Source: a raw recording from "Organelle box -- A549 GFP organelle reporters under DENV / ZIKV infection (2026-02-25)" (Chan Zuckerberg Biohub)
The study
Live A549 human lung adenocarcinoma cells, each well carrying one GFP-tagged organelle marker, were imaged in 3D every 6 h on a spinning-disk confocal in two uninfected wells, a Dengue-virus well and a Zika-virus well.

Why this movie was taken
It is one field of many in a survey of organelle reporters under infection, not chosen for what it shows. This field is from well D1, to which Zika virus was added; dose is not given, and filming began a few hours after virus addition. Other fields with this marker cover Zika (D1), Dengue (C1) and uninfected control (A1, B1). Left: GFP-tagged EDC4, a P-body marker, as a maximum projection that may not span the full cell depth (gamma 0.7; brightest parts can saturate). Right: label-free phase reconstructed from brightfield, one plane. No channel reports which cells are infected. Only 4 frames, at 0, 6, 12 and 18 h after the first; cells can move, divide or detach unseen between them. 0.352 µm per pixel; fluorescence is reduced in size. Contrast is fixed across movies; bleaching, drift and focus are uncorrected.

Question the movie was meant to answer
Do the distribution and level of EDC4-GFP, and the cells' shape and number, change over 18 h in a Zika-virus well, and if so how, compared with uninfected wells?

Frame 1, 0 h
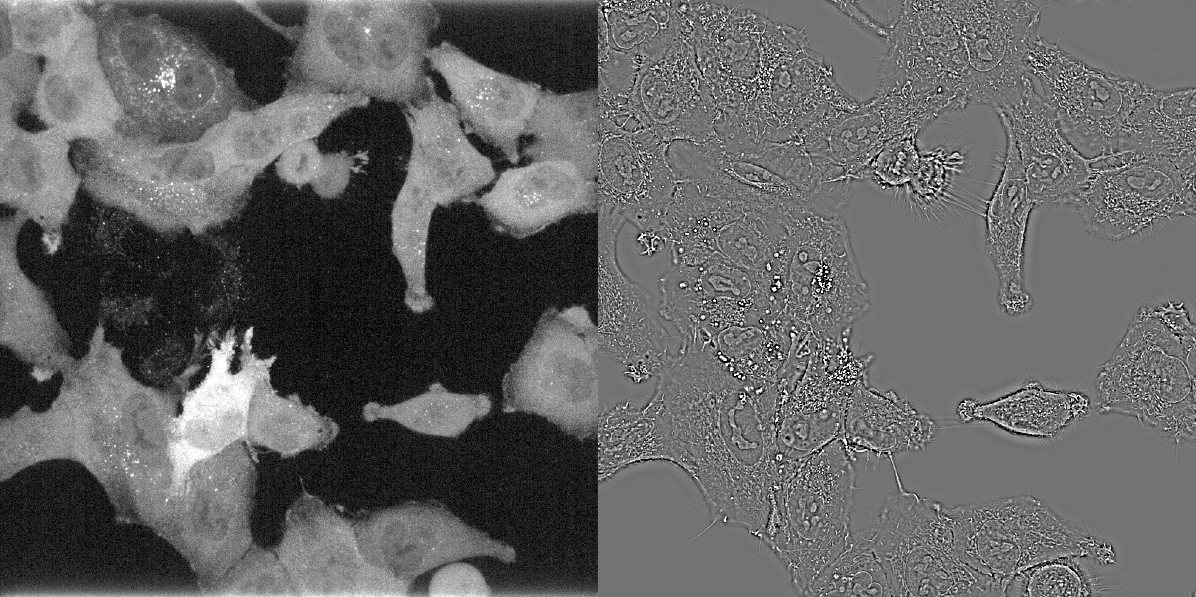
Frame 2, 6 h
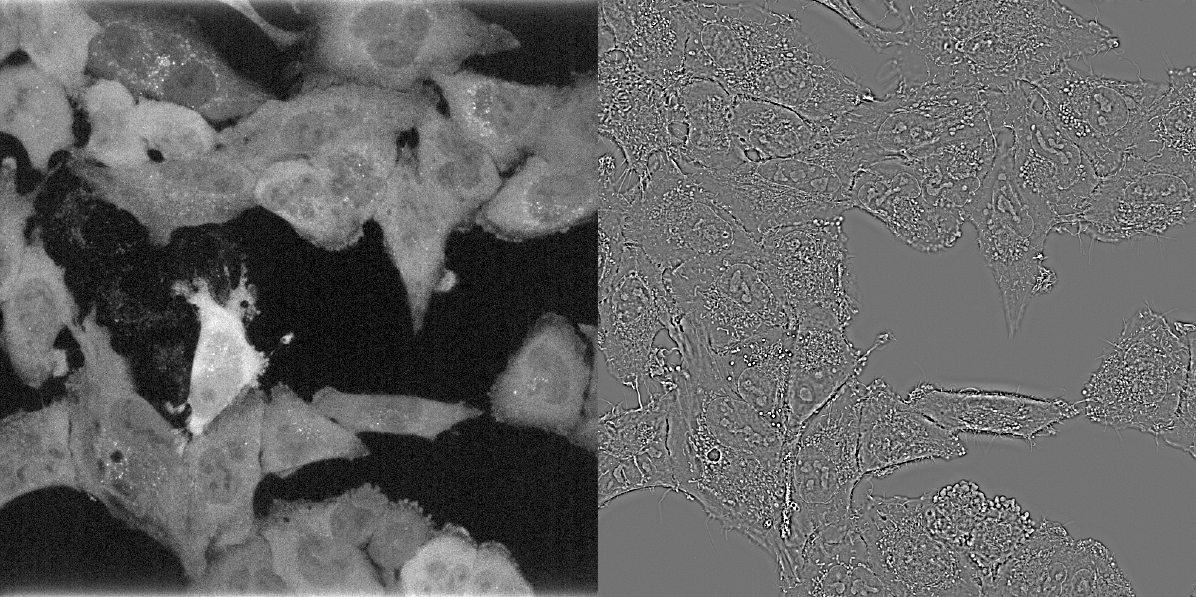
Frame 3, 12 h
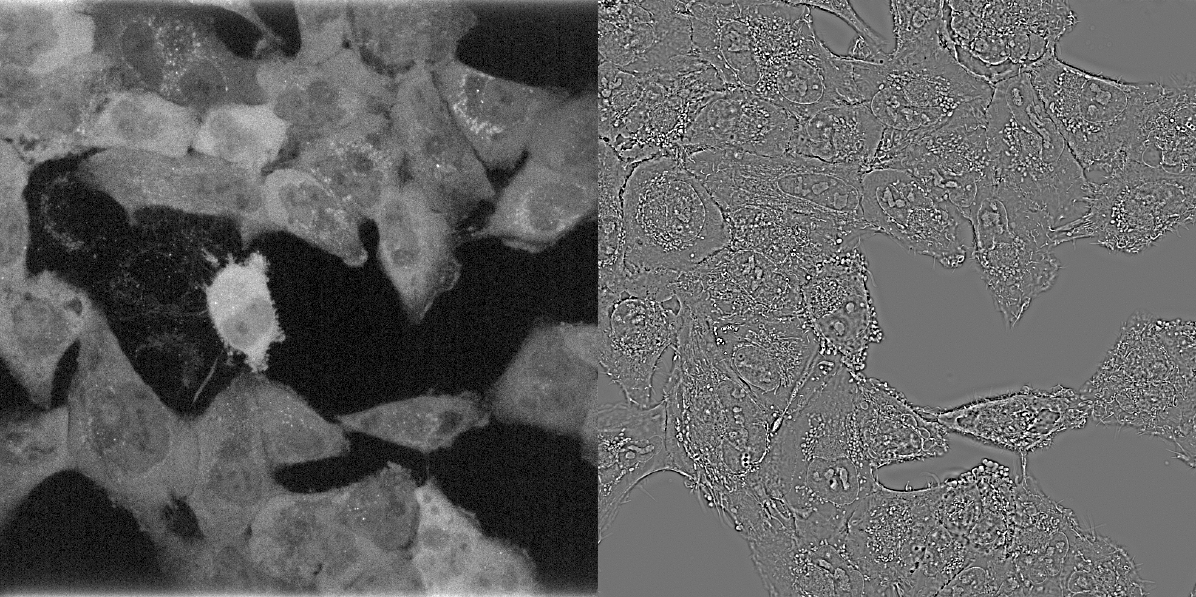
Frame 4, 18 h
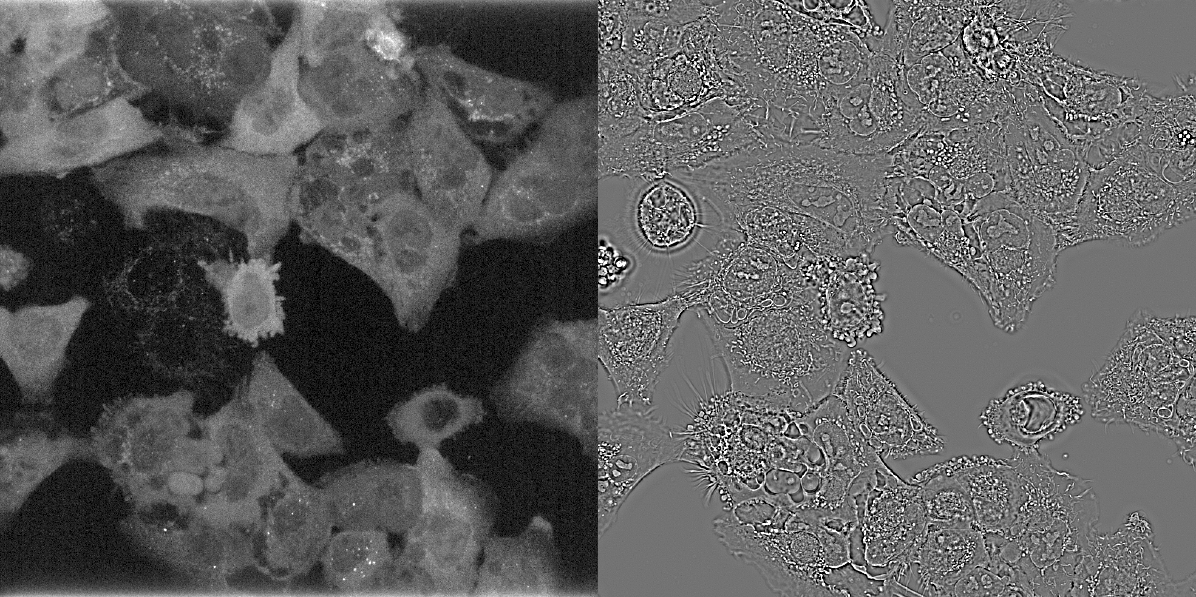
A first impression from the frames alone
Vacuolation appears within one 6 h interval and only in patches of the cell layer. Frames: at 18 h several round, EDC4-GFP-poor compartments crowd a central cell and a retracting lower-left group, while adjoining cells stay spread and smooth. At 12 h the central area was only mottled and the lower-left cells looked largely ordinary. The earlier comparison found no such vacuolation in three uninfected fields. Established: Zika can cause ER-derived vacuolation before a paraptosis-like death. Inference: the patches could mark local viral spread, uneven infection timing or shared local stress. Nothing here shows which cells are infected, and some dark discs could be nuclei of overlapping cells.

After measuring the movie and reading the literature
Hollow compartments appear in scattered Zika-well cells by 18 h
By the last frame some lung cells in the one Zika-virus well hold large hollow-looking compartments beside smooth neighbours, which fits a known effect of Zika, but they begin at different times in different cells and some apparent compartments are probably lobes of nuclei or reporter-filled bulges.

What this field cannot show comes first. No label marks infected cells, ER or DNA, and all Zika fields come from one well, so cause and organelle are inferred.

Zika is reported to fill several cell types with ER-derived vacuoles before a paraptosis-like death. Something of that appearance is seen here. At 18 h a central cell contains round EDC4-GFP-poor areas, and a lower-left cell has retracted around large compartments in phase, while neighbours stay spread. In shuffled, contrast-normalised tiles scored before the key was read, clear large hollows occurred in 2 of 11 tiles of this field and 4 of 14 of a non-overlapping Zika field, against 0 of 29 uninfected and 0 of 15 Dengue tiles. I had seen the fields beforehand, so masking was partial, and tiles are not independent. Coarse phase structure in this field rose from 1.65 to 3.58% between 12 and 18 h, and reached 3.76% in the second Zika field against 0.56-1.58% in the controls and Dengue.

Other measurements are less kind. Two detectors of dark GFP spots did not separate the wells, nor did a coarser phase band; removing the lower-left cell took the main field from 3.58 to 2.74%, and at a strict threshold back to its 0 h level.

The first reading needs three corrections. The compartments are mixed: three round bodies in the lower-left cell are richer in GFP than sampled cytoplasm, with dark gaps around them, and several central discs hold nucleolus-like bodies. Onset is not confined to the last interval: the lower-left cell has one vacuole at 6 h, and a cell just outside the field shows vacuoles enlarging through 12 and 18 h. The patches are essentially single cells: clustering exceeds chance only where one cell spans adjoining tiles, and not in the second field.

The maximum projection could turn gaps, thin areas or overlapping nuclei into dark discs, but does not readily make hollows outlined in both channels.

Zika-associated vacuolation at different times in different cells is the best account, about 0.7 likely. Stress peculiar to this well remains at about 0.2, and local viral spread at 0.1. The record reports no result. The nearest paper opened reviews the same kind of vacuolation in other infected cells; only the cell line, the label-free format and a few cells' asynchronous onset are left as new. Viral antigen, ER, LAMP1 and DNA stains in several wells would decide it.

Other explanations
1. Well-specific stress unrelated to virus (handling, density, medium): not excluded because infection and well are confounded; about 0.2.
2. Nuclei, nuclear lobes or overlapping cells: likely for several central discs (nucleolus-like contents), not for the empty ringed vacuoles in ZIKV_5; about 0.25 as the main account of the central cell. DNA stain needed.
3. Bulges or folded margin in the lower-left cell: fits its GFP-rich bodies; about 0.5 for those bodies, 0.1 for the whole.
4. Endolysosomal vacuoles or macropinosomes: not separable without LAMP1/ER labels; about 0.35 for organelle identity.
5. Processing: maximum projection can hide a vacuole behind bright cytoplasm or make a thin region, intercellular gap or overlapping nucleus look like one; the phase is one reconstructed plane and could ring at edges. Gamma and resizing do not create structures. Projection can explain some GFP-dark patches; it does not readily explain hollows outlined in both independent channels and enlarging over frames. Focus: phase sharpness also rose in controls (71 to 92 in uninf2_8; 85 to 106 in ZIKV_4). Below 0.05 for the whole.

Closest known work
Nearest opened: PMC6971992 (passages), a review: time-lapse and EM showed extensive ER-derived vacuoles in Zika-infected cells before paraptosis-like death. Same: progressive vacuolation with Zika. Differs: origin and infection were established there, not here; not these A549 reporter cells. What is left as new is only this cell line and label-free format, and the asynchrony in a few cells.
PMC5470047 (Monel et al. 2017, the original): not openable; known through citing papers.
PMC9555206 (passages): vacuoles in Zika-infected neural progenitors; cites HeLa, fibroblasts and astrocytes. Fixed EM, other cells.
PMC7508361 (passages): myoblasts at 48 h, vacuolation and nuclear alterations by EM. Other cells.
PMC9431523 (passages): A549 with Zika, impedance falling from about 24 h with rounding. Same cell line; no vacuole passage found.
PMC9640912 (passages): live ER expansion in single Dengue-infected cells. Other virus, expansion rather than large hollows.

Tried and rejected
Two GFP-dark-spot detectors took gaps and nucleoli in controls. The 4-12 px phase band did not separate wells. Disc intensities in a check used wrong crop scaling; replaced by a check. A check gave no output; a check was a syntax error. ZIKV_5 was dropped as a replicate because it overlaps. Local viral spread was not supported by the clustering test. A per-cell count was not made because cell borders overlap; tiles were counted instead.

